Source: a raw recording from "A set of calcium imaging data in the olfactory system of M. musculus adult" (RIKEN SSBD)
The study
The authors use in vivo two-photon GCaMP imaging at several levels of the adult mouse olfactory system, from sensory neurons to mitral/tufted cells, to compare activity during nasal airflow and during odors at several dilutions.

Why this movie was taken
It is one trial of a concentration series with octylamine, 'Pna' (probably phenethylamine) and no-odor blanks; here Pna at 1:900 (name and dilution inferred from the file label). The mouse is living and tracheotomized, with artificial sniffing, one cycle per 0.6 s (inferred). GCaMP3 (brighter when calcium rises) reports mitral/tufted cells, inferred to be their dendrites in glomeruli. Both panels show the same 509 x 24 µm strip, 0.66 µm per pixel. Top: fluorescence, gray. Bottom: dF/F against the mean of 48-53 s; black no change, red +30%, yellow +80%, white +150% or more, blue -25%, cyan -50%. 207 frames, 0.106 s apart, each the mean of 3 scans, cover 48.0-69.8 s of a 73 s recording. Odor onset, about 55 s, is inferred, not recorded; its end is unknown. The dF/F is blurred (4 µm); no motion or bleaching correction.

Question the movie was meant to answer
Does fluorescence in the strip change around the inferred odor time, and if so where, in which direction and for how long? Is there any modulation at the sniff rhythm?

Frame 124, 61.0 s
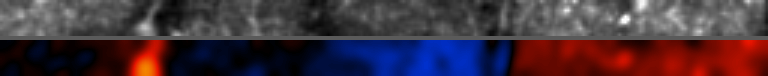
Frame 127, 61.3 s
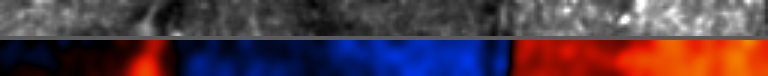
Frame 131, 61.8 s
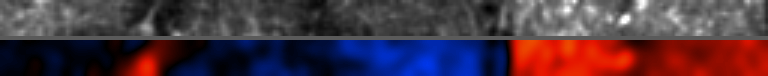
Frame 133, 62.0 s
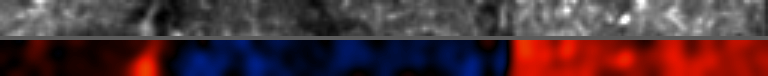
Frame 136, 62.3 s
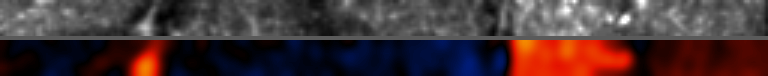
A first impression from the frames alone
Several units change state within about 1 s near 61.2-62.3 s, suggesting an unrecorded odor offset. Seen: the far-right glomerulus surges at 61.2-61.4 s, its neighbor climbs to about +33% by 61.7 s, the center is released at 62.0-62.1 s, and the left-gap signal turns from falling to rising near 62.3 s. The changes have different signs and are sequential, which one brightness or focus change would not readily give. Octylamine trials of the strip lose excitation near this time (earlier notes). Inference: this may be the odor valve closing, with removal of odor releasing some units and exciting others. If so, much of the largest activity in the trial is an offset response.

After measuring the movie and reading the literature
Glomeruli switch together near probable odor end
About six seconds after the inferred odor onset, one patch of mouse olfactory bulb surges for a single sniff, its neighbor becomes active and a silenced patch recovers, probably because the odor was being removed, although no stimulus record exists to prove it.

The test that would settle this, varying odor duration or reading a valve log, cannot be run: the record holds no stimulus trace and all trials share one apparent duration. Odor end is therefore inferred.

The observation itself is real. In the Pna 1:900 trial the far-right glomerulus follows the sniff at 29±14% peak per cycle until about 61 s, reaches 101% in one cycle at 61.5 s, and falls to 14% by 62.4 s; all four sub-strips agree. Its neighbor reaches 75% by 61.7 s and stays active for about two seconds. The center, suppressed by a third since 55.4 s, escapes at 61.99 s. Opposite signs, sharp borders, lateral shifts of at most a quarter pixel and a nearly steady left region exclude a simple artefact. Averaging three scans cannot create events 0.6 s apart.

Two details need correction. The neighbor was rising from 60.3 s, and the gap process turned at 61.9 s as one of several slow humps. Its 59.55 s peak is the strip's largest signal, so the largest activity is not an offset response.

The full order repeats in 2 of 2 Pna trials; in Pna 1:8100 the surge reaches 77% against 33±2%, with center release at 61.89 s. In 2 of 2 octylamine trials the far glomerulus instead loses its excitation between the cycles near 61.35 and 61.95 s. Blind fits end center suppression at 61.65-61.81 s in 3 of 4 odor trials (p≤0.02). That different odors and signs share this time favors removal of the stimulus.

Evidence against a tidy story: at octylamine 1:100 the center does not recover. In the single blank the center's window ends at 61.26 s, but only at p=0.059, with a similar step near 63.3 s, and its neighbor window ends at 58.3 s. Several far and neighbor fits are not significant. Release at the center's sniff peak proves nothing, since pre-odor crossings have the same phase. A fixed delay from onset remains possible (about 13%).

The mechanism is untested. Disinhibition, a non-monotonic concentration response and a closing puff cannot be separated for the surge.

The nearest paper opened is PMC13066794: OFF responses in mitral/tufted glomerular dendrites, with release from inhibition suggested. OFF cells tested by odor duration are in PMC3578271, non-monotonic glomeruli in PMC11908152. The source paper was not reachable. What remains is the one-cycle surge preceding center release by one cycle, in two trials of one animal: a new case of a known kind.

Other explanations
1. Fixed-delay network or adaptation switch from onset, independent of odor end: about 13%. For: constant delay in every trial, drift of neighbor and gap process from 60 s. Against: similar time across two odors and a 9-fold Pna dose range, with opposite-signed units; weak same-time end in the blank (p=0.059). Not testable here.

2. Brightness, focus or motion artefact: about 2%. Against: opposite signs, glomerular borders, shifts at most 0.25 px, quiet left region, repeat in 2 of 2 Pna trials.

3. Flow or mechanosensory change at valve closing with no chemical part: about 5% as the whole account. May contribute to center recovery. Against: the 1 blank shows no far surge (16-20%, below its own odor-window maximum), no sustained neighbor hump (7±5%) and no gap response (-4±1%).

4. Gap process as a separate slow signal: open, about 40% for that component. Second hump in 4 of 4 odor trials, a third in 3 of 4 (68.2, 69.1, 68.9 s; absent in Pna8100), spacing irregular (4-6 s). Its turn is not independent evidence of offset. Absent in the blank.

5. For the surge only: disinhibition (about 50%), non-monotonic response to falling concentration (about 30%), rebound or valve-closing puff (about 20%). Not separable; these are judgments.

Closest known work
NEAREST: PMC13066794 (passages read): same kind of signal, two-photon GCaMP of mitral/tufted glomerular dendrites in mice, 5 s odors. Distinct, anticorrelated ON and OFF glomerular responses; the authors suggest release of odor-evoked inhibition. Differs: awake, GCaMP6f, trial averages over hundreds of glomeruli; in the passages returned I saw no sniff-cycle ordering or artificial sniffing. Left as new: only the one-cycle surge before the center's release, in 2 Pna trials.

PMC3578271 (passages read): OFF calcium responses in juxtaglomerular neurons; varying odor duration showed that they follow odor end. That is the control missing here. Differs: synthetic dyes, juxtaglomerular neurons.

PMC11908152 (passages read): mitral/tufted glomeruli respond non-monotonically to concentration, explained with inter- and intraglomerular inhibition. Gives a route for a surge as odor falls. Differs: passages concern concentration series, not offset.

PMC8059884 (passages read): glutamate input can outlast odor offset; relevant to slow decay, not to sequential switching.

PMC8127944 (passages read): onset and offset periods excluded from its tracking analysis.

PMC6597857 (abstract opening only): artificial inhalation and two-photon imaging, single inhalations; not opened.

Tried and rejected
- Lateral motion, display saturation and repeated frames: rejected.
- Change of sniff rate at the switch: fitted rhythm stays 1.665-1.685 Hz before, during and after; rejected.
- My own argument that release is clocked by inhalation because it falls at the center's sniff peak: rejected as circular, since ordinary pre-odor crossings fall at the same phases.
- Claim that the center returns a full cycle earlier in Oca8100 than in Pna: weakened. Its peak returns in the first cycle (61.36 s), but its cycle mean is still -15% and the blind fit ends at 61.66 s, like Pna8100.
- Blank window as a firm control: weakened to suggestive (p=0.059). The earlier p=2e-4 treated successive cycles as independent.
- Gap reversal as independent evidence for offset: rejected; it is one of several slow humps.
- 'Largest activity in the trial is an offset response': rejected for the strip as a whole, because the gap process peaks at 246% at 59.55 s; true for the far glomerulus and its neighbor only.

